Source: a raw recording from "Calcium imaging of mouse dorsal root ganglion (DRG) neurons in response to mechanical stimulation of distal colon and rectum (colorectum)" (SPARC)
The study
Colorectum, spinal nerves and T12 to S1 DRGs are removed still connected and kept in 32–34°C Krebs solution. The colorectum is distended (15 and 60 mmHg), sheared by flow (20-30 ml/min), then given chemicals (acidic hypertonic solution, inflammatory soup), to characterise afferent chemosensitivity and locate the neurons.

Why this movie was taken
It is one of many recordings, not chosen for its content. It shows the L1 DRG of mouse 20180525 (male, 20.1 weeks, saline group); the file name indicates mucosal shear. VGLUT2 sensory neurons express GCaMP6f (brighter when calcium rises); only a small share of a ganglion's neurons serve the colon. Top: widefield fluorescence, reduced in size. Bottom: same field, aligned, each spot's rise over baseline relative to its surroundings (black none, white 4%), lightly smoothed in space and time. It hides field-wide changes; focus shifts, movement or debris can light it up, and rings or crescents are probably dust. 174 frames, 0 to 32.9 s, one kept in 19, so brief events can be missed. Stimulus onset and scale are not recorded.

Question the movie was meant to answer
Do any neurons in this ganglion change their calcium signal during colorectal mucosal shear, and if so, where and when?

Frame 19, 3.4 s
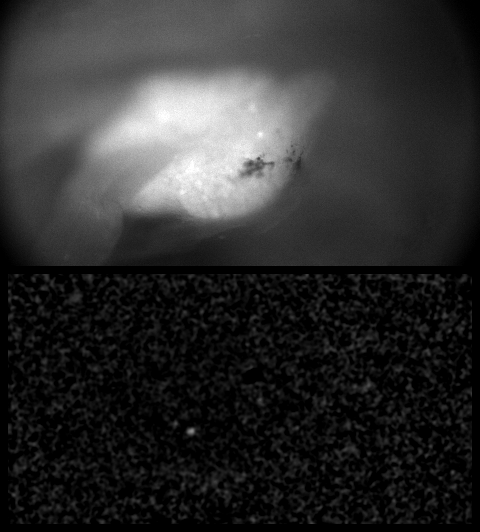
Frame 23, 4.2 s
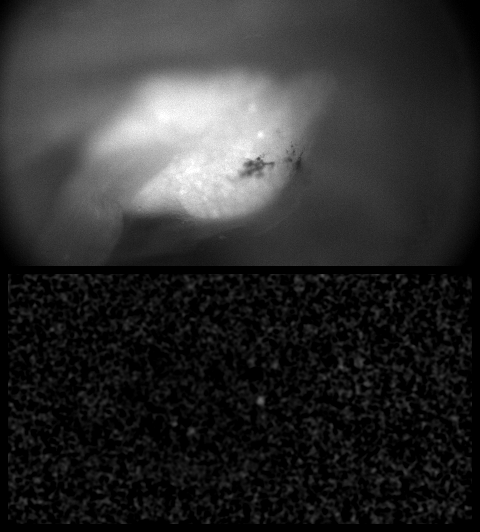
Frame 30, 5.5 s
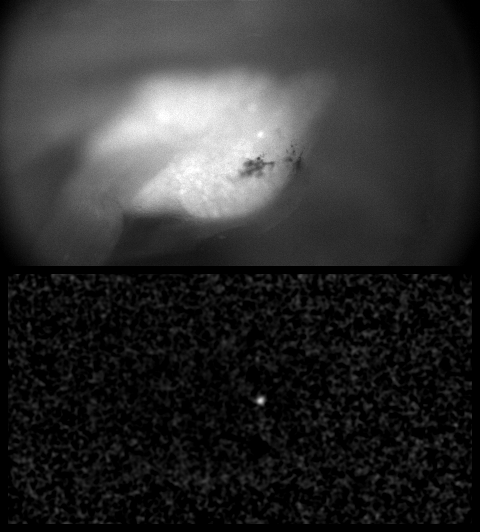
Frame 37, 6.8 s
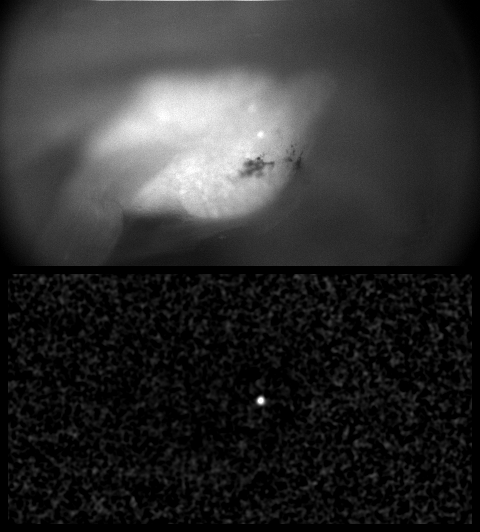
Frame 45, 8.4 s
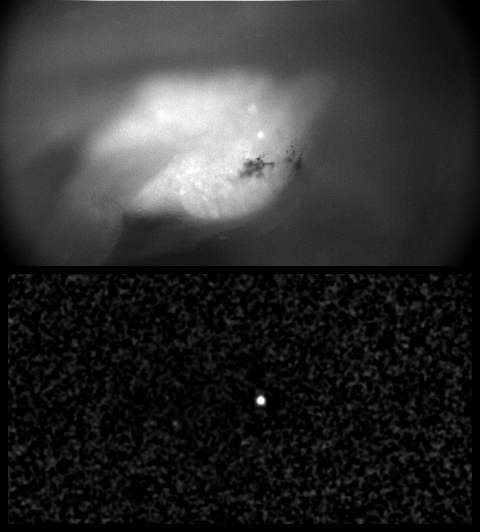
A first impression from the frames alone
A single cell shows a long calcium episode that builds and holds for seconds, then collapses quickly. Seen: the cell creeps up from about 1 s, emerges by 3.4 s, saturates the map before 6.8 s, eases from about 10 s, then falls by about half between 13.7 and 14.3 s and is near baseline at 15.4 s. Its width does not change with brightness and nearby somata do not follow. Inference: the slow build and faster final fall suggest entry that sums or accelerates and then drops out, such as a slowly adapting train, release from stores, or calcium overload in a stressed cell. The asymmetry is not what smooth focus drift would most simply give. Unless spikes can be resolved, it should not be counted as an ordinary afferent response, and a rule requiring a fast rise would miss it.

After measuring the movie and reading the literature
Slow calcium swell real, sudden collapse not
One bright cell in the sensory ganglion slowly brightens and then dims over about 15 seconds, with no sign that it dims faster than it brightens; the apparent sudden collapse comes mainly from a clipped display, and similar slow swells occur at other spots in this ganglion.

The test that would settle the mechanism cannot be run here: no reference dye, no spike block, no stimulus timing, and one frame in 19. What follows concerns the shape and recurrence of one cell's signal.

The first reader saw a small cell above the melanocytes brighten slowly, hold, then collapse. The brightening is real; the collapse is mostly display.

Measured against its surround, cell A climbs from about 2 s, peaks 4.7% above baseline at 9.3 s and returns near 17.5 s. None of 300 control points in the same movie exceeded 2.5%. The untouched disc rises 4.2% while its surround falls 0.3%, and odd and even frames give the same curve, so registration, normalisation and frame skipping did not make it. Melanocytes in the same plane keep their contrast, and shifts stay below half a pixel. A tilt confined to one cell cannot be excluded strictly.

The map is pegged at white from about 6 to 13 s, and A's centre clips in the raw image. Unclipped pixels take 3.6 s from a quarter to three quarters and 4.6 s back, with overlapping intervals. Straight-line fits to the whole disc make the fall slightly steeper in two of four windows and shallower in two. Asymmetry therefore cannot carry the reader's mechanism.

Nor is it a lone event. A swells less strongly at 19-24 and 25-28 s, and again in one of five other movies, under distension. It was bright but almost flat in the lyr2 shear movie, which counts against a simple shear response. In four other movies of this ganglion 15 of 18 active spots are slow, 9 of them complete, against none of 1,200 control points; some spots repeat between movies. The second mouse gave one short burst among movement, so I claim nothing beyond this ganglion.

Cause is inferred. The nearest paper I opened, PMC7991386, says spikes last about 1.3 s and that faster trains fuse into a large transient of unreliable size and rate. A train of changing rate would give this trace. I found no spike-sized steps in A, but my test sees only those near 3%. Store release or oscillation is possible. Overload in a dying cell is disfavoured because the signal recovers.

One point of the reader's holds: the paper's rule of 3% in 200 ms, with a 0.3-5 Hz filter for shear, would probably pass over A, whose largest two-frame (0.38 s) rise is 1.8%. What remains new is modest: slow swells of unknown origin, not described in that paper's text. Its trace figures were unavailable.

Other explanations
1. Spike-independent calcium (stores, oscillation): about 25%. For: smooth, no visible 3% steps. Against: no direct test; fused or small spikes would look the same. 
2. Shear-evoked slowly adapting response: 10-15%, overlapping the spike-train reading. For: A is brighter in 2 of 2 shear movies in planes where it is visible. Against: onset unknown; it also swells in the distension movie, and is nearly flat in the lyr2 shear movie. 
3. Stressed or dying cell, calcium overload: about 8%. For: A and B brighter than neighbours; excised tissue. Against: recovers in full and swells again. 
4. Non-neuronal capsule cell: about 10%. For: sharp in the melanocyte plane where nearby somata are unresolved. Against: soma-like size, VGLUT2-Cre, also seen in the lyr2 plane. 
5. Focus, movement or debris: about 4%. Against: checks. Caveats: A's rise profile broadly resembles its resting profile, the whole-movie focus measure correlates -0.37 with A, and a local tilt confined to one cell is not excluded. 
6. Display clipping as the cause of the 'rapid collapse': about 80%. Against: two of four fit windows on a disc that includes clipped pixels give a slightly steeper fall. 
7. Aliasing by keeping 1 frame in 19: about 1%. Odd and even halves agree and the surround does not follow; excerpting cannot hide spikes from us fairly, though, so it does limit the spike test.

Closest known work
Nearest: PMC7991386 (opened), same lab and preparation, fused summed GCaMP6f signals at higher rates. What differs, and is left as new: a slow waxing and waning cell with no known onset, whose spikes are unresolved. 
PMC6513768 (opened): same preparation, L5-S1, 100 frames/s; summation above 0.5 Hz, spikes resolved to 4 Hz, elevated level at 8 Hz. Evoked; slow swells not described in passages read. 
PMC11017743 (passages opened): spontaneous calcium activity in L4 DRG in inflamed mice, silenced by nerve lidocaine. Differs: in vivo, GCaMP6s, inflammation. 
PMC12140901 (passages opened): clustered firing after nerve injury linked to vascular movement. Differs: groups of neighbours, injury. 
PMC11024818, PMC10564127 and PMC5742109 (search openings only): satellite glia signals and store-operated entry; leads only.

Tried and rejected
Faster final fall: not supported on unsaturated pixels; line fits disagree by window. Focus: no correlation within the event (-0.08 melanocytes, +0.10 Laplacian); whole-movie Laplacian -0.37. Motion ≤0.4 px. Neighbour spread: none. A-B coupling: correlation -0.26, no clear relation. Spike steps: none, with a test sensitive only near 3%. Aliasing by frame skipping: odd/even halves agree. Earlier spot list used loose thresholds and no control; replaced by a strict list with 300 control points per movie, which cut the complete slow swells in the four sister movies to 9. In one control set (lyr1_2) a downward excursion reached 2.6%, just over the 2.5% threshold, though no upward one did. Gaussian width is unusable at baseline. Shear-linked resting brightness: noted, not claimed.

